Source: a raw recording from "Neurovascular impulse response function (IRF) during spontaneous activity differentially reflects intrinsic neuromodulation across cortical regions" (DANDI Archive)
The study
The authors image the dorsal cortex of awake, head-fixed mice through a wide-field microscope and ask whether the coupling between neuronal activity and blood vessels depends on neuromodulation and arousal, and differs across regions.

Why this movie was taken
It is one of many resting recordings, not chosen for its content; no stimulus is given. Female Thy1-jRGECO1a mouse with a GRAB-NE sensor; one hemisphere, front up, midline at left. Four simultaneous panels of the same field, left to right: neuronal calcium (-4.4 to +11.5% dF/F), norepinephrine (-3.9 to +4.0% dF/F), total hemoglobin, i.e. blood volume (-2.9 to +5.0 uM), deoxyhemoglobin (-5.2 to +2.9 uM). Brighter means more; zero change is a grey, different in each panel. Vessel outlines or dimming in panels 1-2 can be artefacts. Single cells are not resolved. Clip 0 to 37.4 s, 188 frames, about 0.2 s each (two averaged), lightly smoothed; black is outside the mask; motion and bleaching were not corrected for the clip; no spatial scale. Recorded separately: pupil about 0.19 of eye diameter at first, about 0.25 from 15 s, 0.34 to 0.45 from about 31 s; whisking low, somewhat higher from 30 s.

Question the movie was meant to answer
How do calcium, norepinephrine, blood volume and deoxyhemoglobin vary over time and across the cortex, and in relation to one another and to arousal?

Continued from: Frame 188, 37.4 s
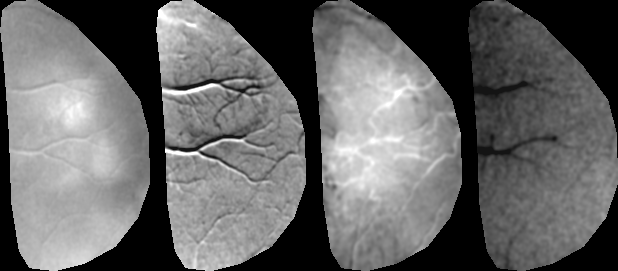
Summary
Local cortical firing can dilate nearby arterioles, while a shared drive alters blood supply across the hemisphere; inflow then washes deoxyhemoglobin out, last through presumed veins. At 0.0 s, with a small pupil, blood volume was low and deoxyhemoglobin high. Until about 31 s, the cortex alternated brief calcium bursts with quiet patches, probably up and down states. Medial-central cortex burst repeatedly, for example at 3.6, 7.6, 12.0, 15.6 and 19.6 s, the last two spreading across the hemisphere, while lateral networks often fired separately. Blood volume emptied and refilled every 2 to 5 s, with troughs such as 5.2, 9.6, 17.4, 22.4 and 30.2 s, and deoxyhemoglobin followed inversely about 0.4 s later. From 31.4 s, as pupil and whisking increased, calcium rose across the whole cortex and stayed several percent above zero to the end. From 32.6 s branching arteries filled strongly, and by 37.4 s central tissue still held extra blood while deoxyhemoglobin stayed low.

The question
The movie answers partly. Calcium is patchy, whereas blood volume is more widespread. Before arousal, once the hemisphere-wide swing is removed, regional blood volume follows regional calcium by about 1 s, most tightly in medial-central cortex (r = 0.70) and weakly in lateral cortex. The hemisphere-wide swing itself is barely related to mean calcium, so it needs another drive; in other work a global component of blood volume tracks pupil size (PMC4922613). Norepinephrine signal mirrors blood volume within 0.2 s (r about -0.85) without leading it, so its fast swings are probably absorption and need not be driving constriction. Beneath them, at equal blood volume, it steps up with the pupil, by about 0.6% at 15 s and a further 1.5% or more from 31.4 s, and stays up. Another recording of this mouse shows the same with a pupil dilation, and noradrenergic axons track pupil elsewhere (PMC10238096), so arousal-linked release is probable, although crosstalk or imperfect correction could change its size. Arousal accompanies strong central hyperemia but almost no frontal filling at similar calcium to lateral cortex, suggesting regional differences. One large arousal episode cannot establish dependence.

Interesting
First, during low arousal blood volume swings near 0.26 Hz, faster than the roughly 0.1 Hz vasomotion described in awake mice (PMC12361817), and gives way to sustained filling after 32.6 s. Arousal may switch the vascular drive. I am fairly sure of the swings, but not their cause; record breathing, heartbeat and arteriole diameter, and repeat across arousal transitions.

Second, presumed veins abruptly lose total hemoglobin and brighten in the norepinephrine panel at 15.2, 18.8 and 31.4 to 31.6 s, as broad calcium bursts begin. They darken across their full width, which argues against a sideways shift, but axial movement or spectral error remain possible besides brief venous emptying. Two-photon imaging of venous diameter and red-cell flow, with motion correction, would decide.

Third, before arousal medial-central calcium recurs about every 4 s (autocorrelation 0.48), close to the deoxyhemoglobin rhythm, sometimes with widespread silence between. A thalamocortical or cortical slow rhythm could pace both, or absorption could leak into calcium. Test with longer recordings, multi-site electrophysiology and thalamic silencing.

